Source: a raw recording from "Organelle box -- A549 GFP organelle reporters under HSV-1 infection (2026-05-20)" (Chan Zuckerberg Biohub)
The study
Live human lung adenocarcinoma A549 cells, each well carrying one of eight GFP-tagged organelle markers, were left uninfected or given mCherry-tagged herpes simplex virus 1 (HSV-1) at MOI 3 and imaged every 3 h on a spinning-disk confocal.

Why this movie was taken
It is one of 16 fields from infected well C3; nine fields of uninfected well D3 carry the same marker. The collection follows organelle reporters with and without infection; this field was not chosen for what it shows. Four panels of one field: top left, GFP-tagged COG8, a Golgi marker (maximum projection, which may not span the cells' whole depth); top right, label-free phase, one plane; bottom left, the virus's mCherry, which fills infected cells, one plane; bottom right, Hoechst (DNA), one plane. Eight frames at 0, 3, 6, 9, 12, 15, 18 and 21 h after virus addition; 0.349 µm per pixel. Cells can move, divide or detach unseen between frames. Fluorescence has fixed contrast and gamma 0.7, and the brightest parts can saturate; bleaching, drift and focus are uncorrected. Fields of one well may overlap and are not independent replicates.

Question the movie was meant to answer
Do the COG8 signal, cell shape, viral mCherry and nuclear DNA change over 21 h after virus addition, and if so when and in which cells?

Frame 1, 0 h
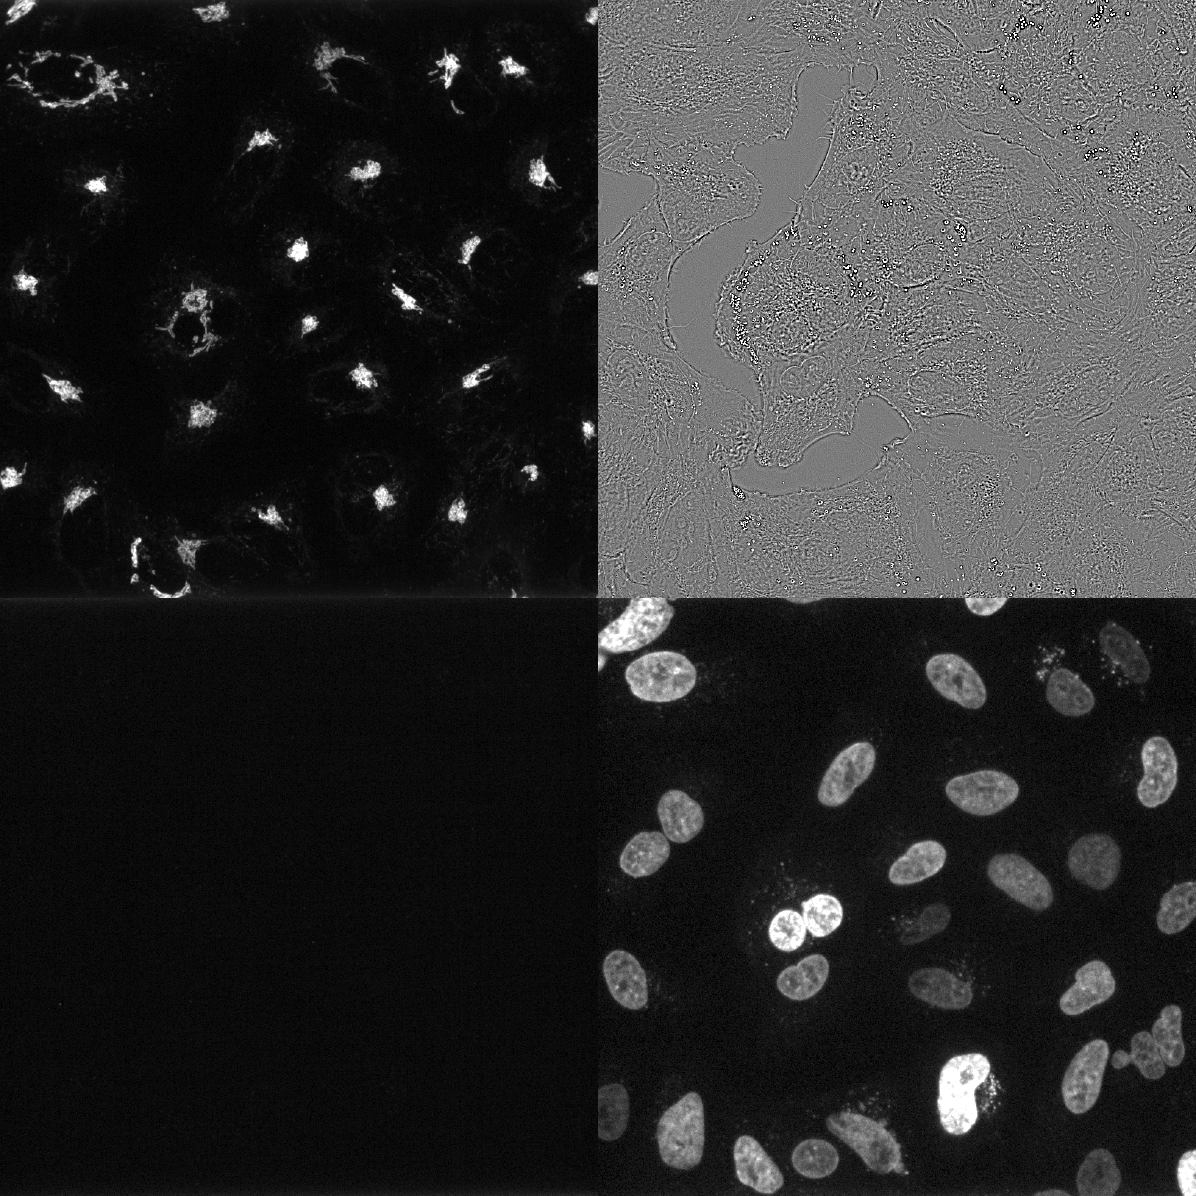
These are flat, adherent A549 lung carcinoma cells, each with a Golgi that sorts and glycosylates cargo from the ER. COG8 belongs to the COG complex, which tethers vesicles recycling enzymes between Golgi cisternae, so the tagged protein reports where Golgi membranes lie. HSV-1 is known from other work to deliver its DNA to the nucleus, express genes in a timed cascade, build replication compartments that push host chromatin aside, and take its final envelope from trans-Golgi and endosomal membranes, often with Golgi fragmentation. The experiment asks when, and in which cells, such changes appear.

At 0 h, infection has left no visible trace. No cell shows mCherry above background, as expected before viral genes are expressed, so this cannot tell which cells virus has reached. Most cells hold COG8 in one compact juxtanuclear cluster, consistent with an intact Golgi ribbon; a few have ribbons stretched around the nucleus, including one that probably serves a binucleate cell. The cells spread thinly with ruffled margins beside a cell-free gap. Nuclei are mostly smooth ovals with textured chromatin and dark nucleoli, though one at the field's side looks lobed or fragmented. Hoechst brightness already varies, probably from DNA content, dye uptake and focal position, so each nucleus is best compared with itself.

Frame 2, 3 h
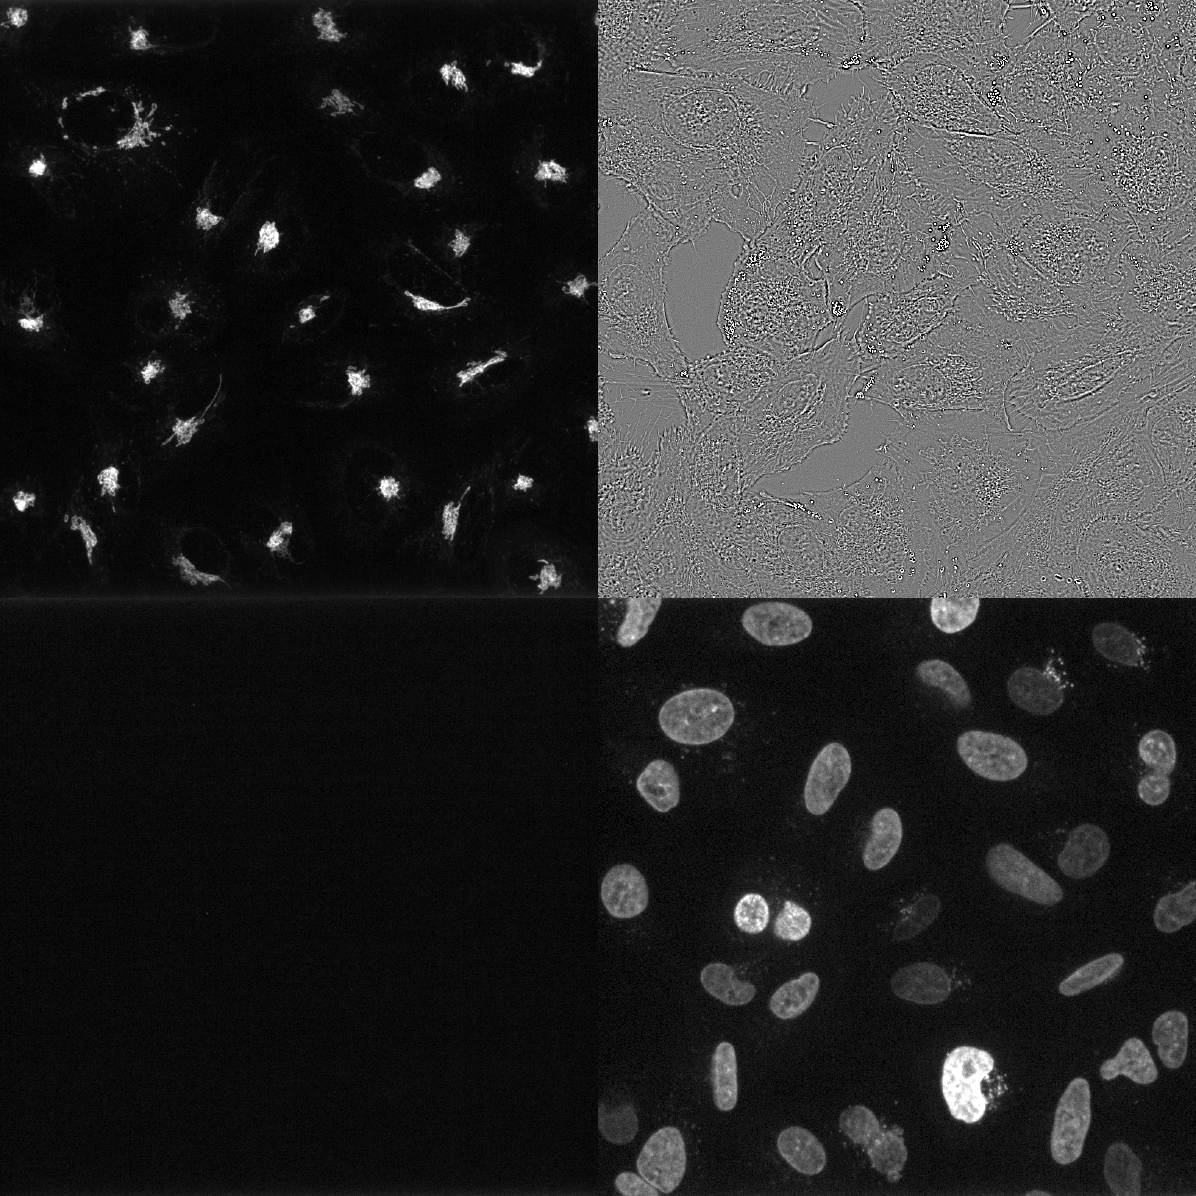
The cells still behave as healthy, motile epithelial cells, and three hours after virus addition none makes detectable mCherry. That does not exclude entry: HSV-1 immediate-early genes are known to start within this time, but the reporter must be expressed, accumulate and mature before it shows. The monolayer is moving into its free space: cells have spread and bridged the cell-free gap, splitting it into smaller pockets, with no general rounding.

Golgi ribbons remain intact and mobile. COG8 stays in compact juxtanuclear clusters in most cells, and two extended ribbons have partly gathered: the probable binucleate cell now has a compact cluster near its slightly separated nuclei, and the large cell's ring is weighted to one side. This is the opposite of viral dispersal, and probably reflects ordinary microtubule-based remodelling during migration.

Many nuclei have shifted or turned, without clear chromatin margination. Some look dimmer or smoother in Hoechst, but bleaching or focus could explain that. The lobed nucleus persists, so its irregularity predates visible infection.

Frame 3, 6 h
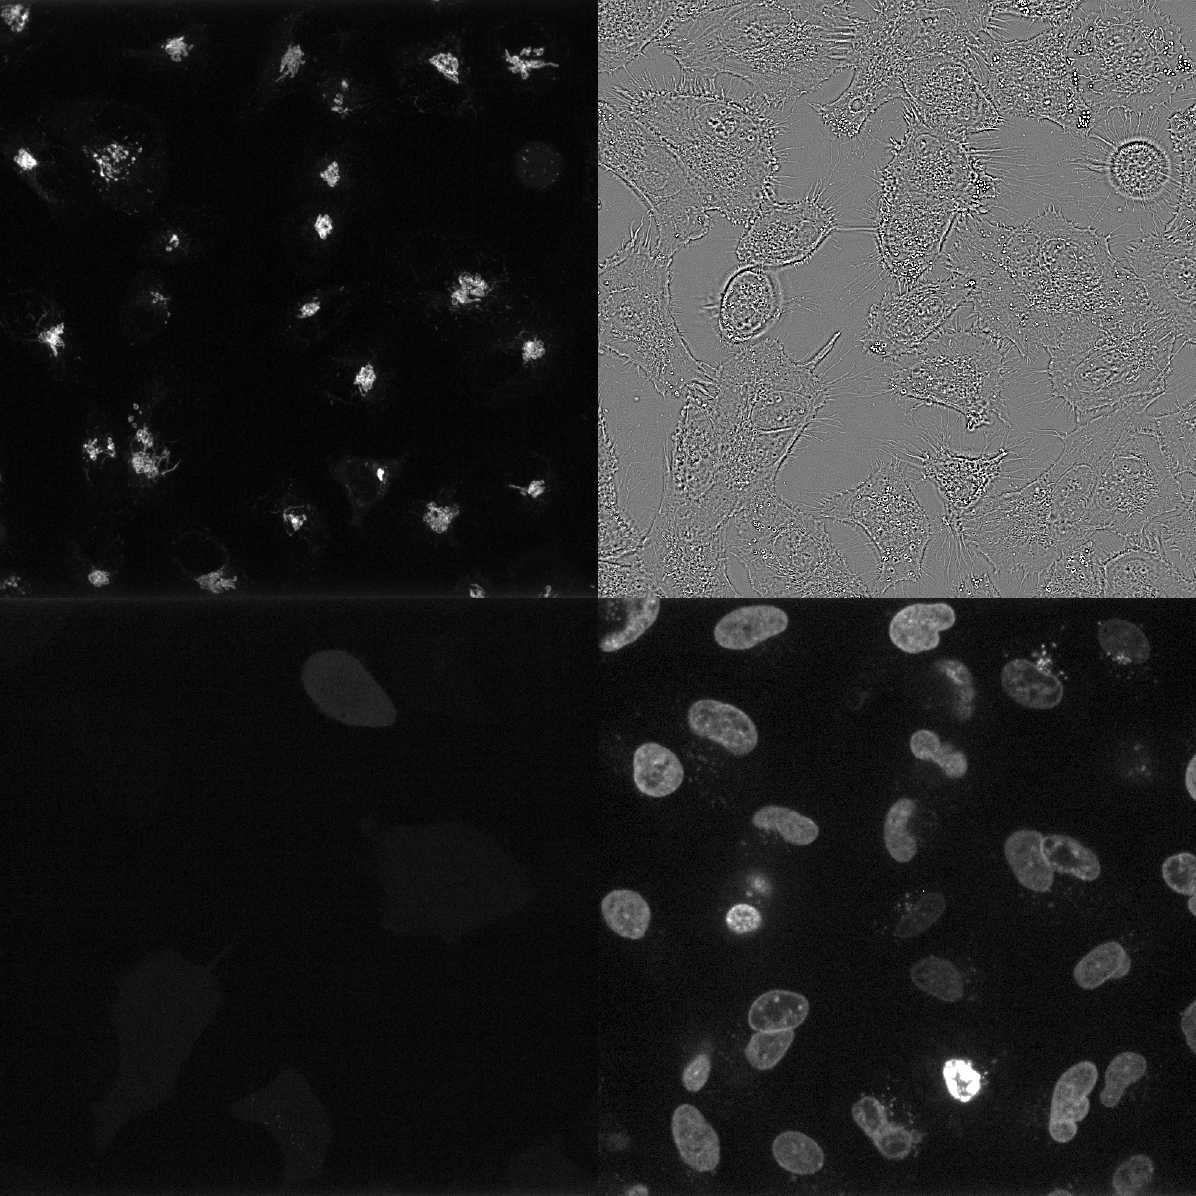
Between 3 and 6 h, infection becomes visible and the monolayer's spreading reverses. Viral mCherry fills at least five cell bodies, and several more carry a trace barely above background. Cells withdraw from neighbours, leaving fibres across reopened gaps, before most express reporter. Uninfected fields are closing their gaps at this age, so the retraction probably belongs to infection or its inoculum.

Golgi changes differ between cells. The ribbon breaks into a few pieces in the brightest mCherry cell and into puncta in the large cell, which has only a trace; another trace cell keeps its ribbon. Two cells round up without mCherry: the one with very bright paired nuclei keeps a small COG8 cluster, while the other becomes a sphere with diffuse COG8, as in an uninfected mitotic cell. A contracted, mCherry-negative cell with diffuse COG8 and a shrunken, bright nucleus is probably dying.

Two mCherry-positive bodies contain abutting nuclei that were apart at 3 h, and in one of them two COG8 clusters have become one, perhaps through fusion. In each pair one nucleus has a brighter rim and cleared interior, consistent with viral replication compartments displacing chromatin.

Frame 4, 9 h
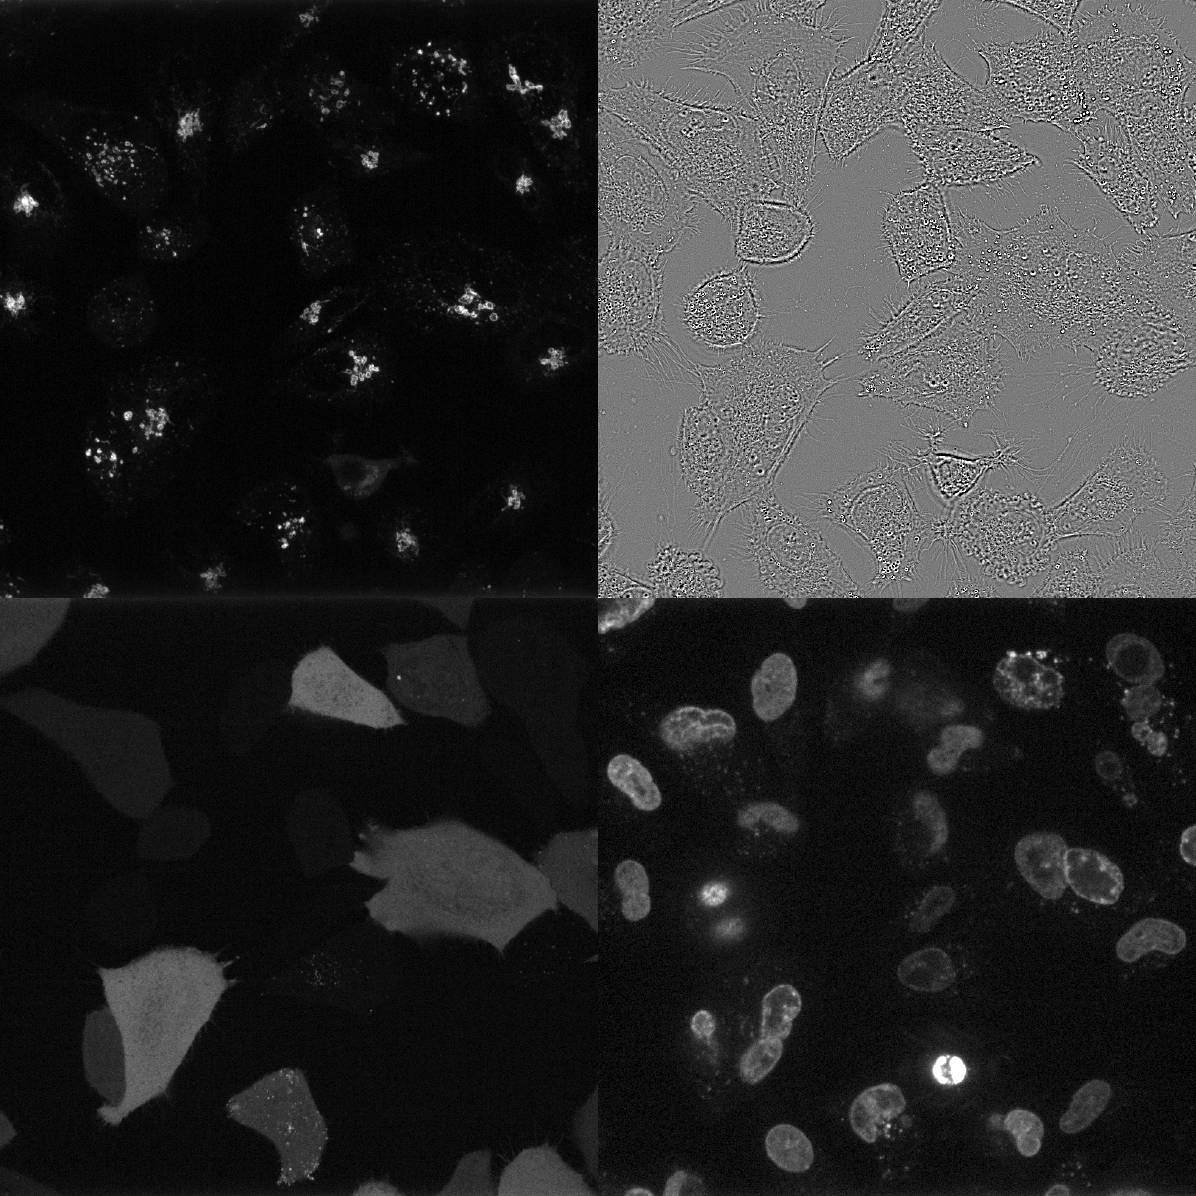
Between 6 and 9 h, viral gene expression spreads from a few cells to about a quarter of the field: mCherry rises steeply in the earliest positive cells and appears in many that were blank at 6 h. With MOI 3 and so little time, this staggered onset probably reflects unequal virus dose and speed of infection rather than a second round of spread.

Golgi breakdown now tracks infection more closely. A cell with only a trace of mCherry at 6 h turns its compact ribbon into COG8 puncta ringing a nucleus with patchy, cleared chromatin. The large cell, whose ribbon broke up while its reporter was barely detectable, is now clearly mCherry-positive with a bright-rimmed, indented nucleus. The rounded cell with very bright paired nuclei loses its last COG8 cluster as faint mCherry appears. Yet the bright body with two abutting nuclei keeps clustered COG8, so Golgi state does not simply follow reporter level; most negative cells keep compact ribbons.

The diffuse-COG8 sphere has gone, and flat cells with small, partly fragmented nuclei and compact COG8 lie where it stood, favouring mitosis with faulty chromosome segregation, though division went unseen. The contracted, mCherry-negative cell condenses its nucleus further, consistent with apoptosis.

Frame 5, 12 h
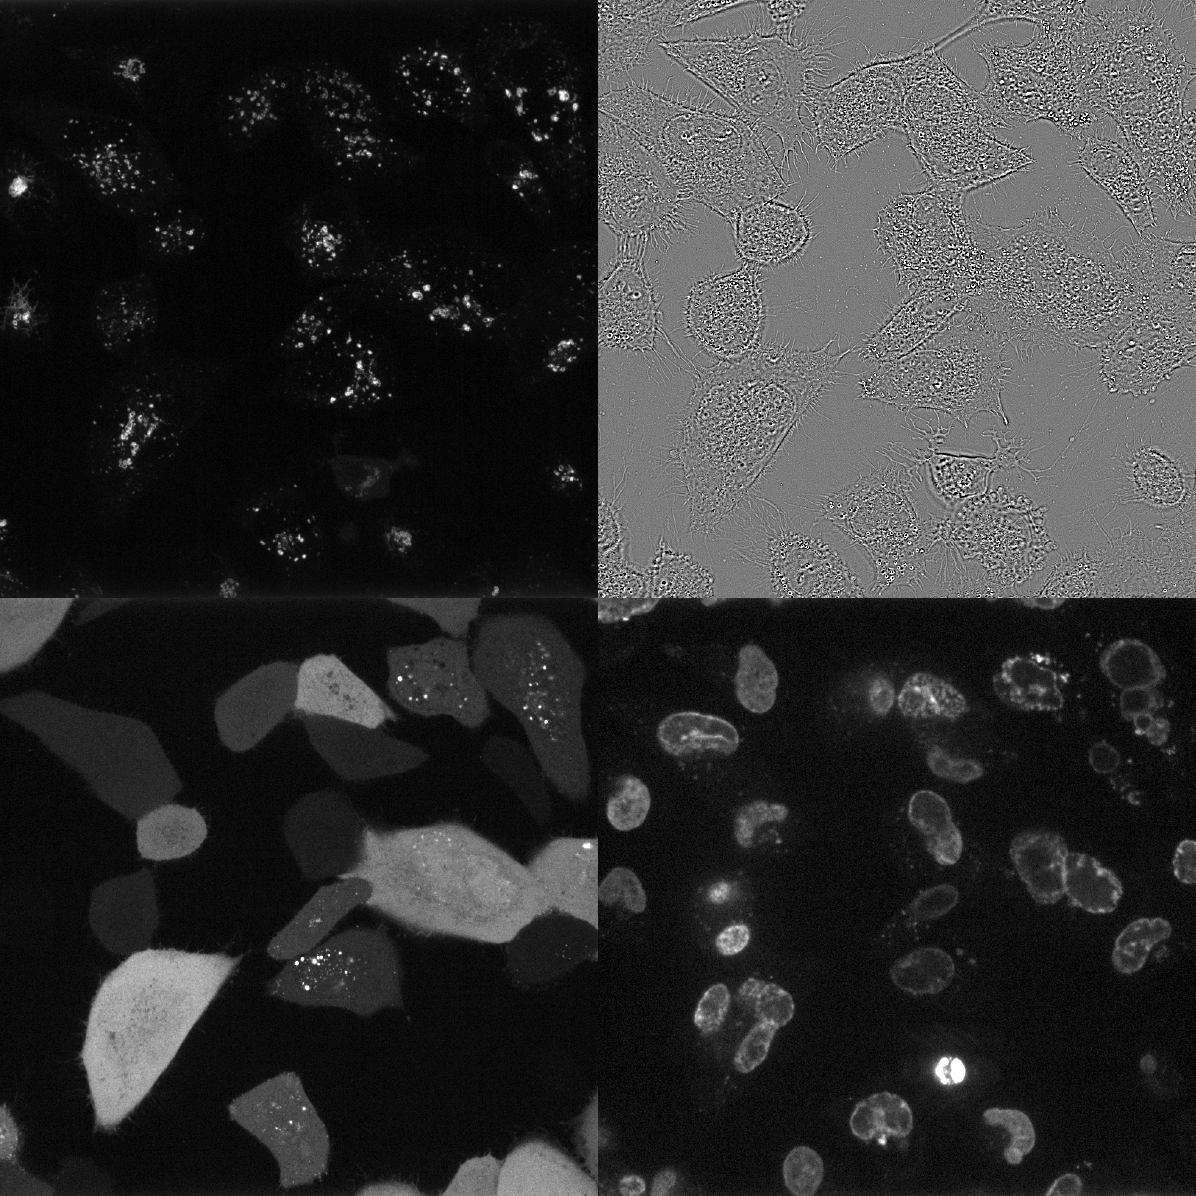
Between 9 and 12 h, infection becomes nearly field-wide and Golgi breakdown follows. Diffuse mCherry now fills most cells, and COG8 scatters into puncta even in the bright binucleate body that still held a cluster at 9 h. The share of COG8 area held in ribbon-sized pieces falls from about three quarters to two fifths. Cells without clear mCherry still hold clusters: of two at the field's side, one keeps a tight ribbon, while the other, with a first trace of mCherry, opens its ribbon into radiating tubules. Dispersal therefore tracks viral expression, although its timing relative to reporter onset varies.

The infected cells probably also fuse: a dim cell and its brighter neighbour become one evenly mCherry-filled body with three nuclei, and their two COG8 groups gather centrally. Unseen overlap remains possible.

More nuclei show bright rims and cleared interiors, consistent with expanding replication compartments. Several cells accumulate mCherry puncta, mostly away from COG8, perhaps reporter in lysosomes or autophagosomes, which this movie cannot identify. The rounded cell with very bright paired nuclei is now clearly mCherry-positive with abundant COG8 puncta, favouring infection over simple dying. The condensed, mCherry-negative cell barely changes.

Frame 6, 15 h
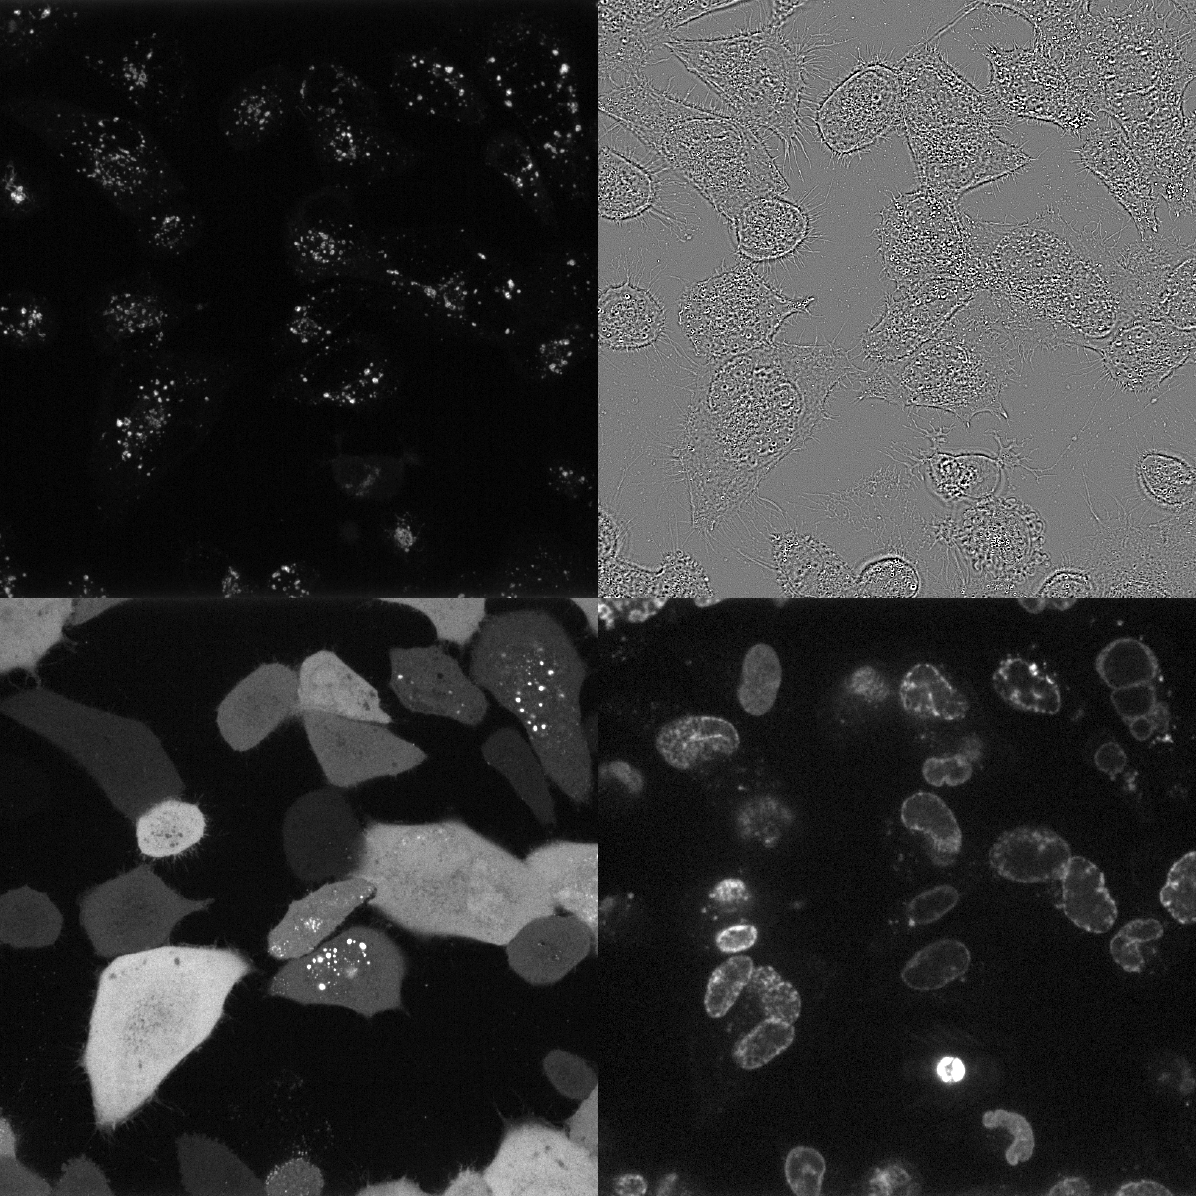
Between 12 and 15 h, infection reaches the slower cells. The side cell with the opened ribbon at 12 h becomes clearly mCherry-positive, rounds and scatters COG8 into puncta; the other rounds too but has at most a trace of mCherry and holds a tight cluster. These late cells may have received little virus or caught it from neighbours, which this movie cannot separate. In a well-spread mCherry-negative cell with a smooth nucleus, the COG8 cluster loosens, so Golgi change may here precede detectable reporter.

Established cells diverge in shape. One infected cell withdraws and rounds, leaving faint membrane remnants, as adhesion weakens, while the formerly rounded cell with very bright paired nuclei spreads again as its mCherry rises. Touching cells keep sharp mCherry differences, so fusion is not general.

The bright body's two abutting nuclei enlarge from about 800 to 950 µm² of combined section and stay rimmed and cleared, consistent with continuing replication; the trinucleate body's nuclei change shape without clear overall growth. mCherry puncta enlarge in several cells, suggesting continued accumulation. The condensed, mCherry-negative nucleus is unchanged, fitting an already dead cell.

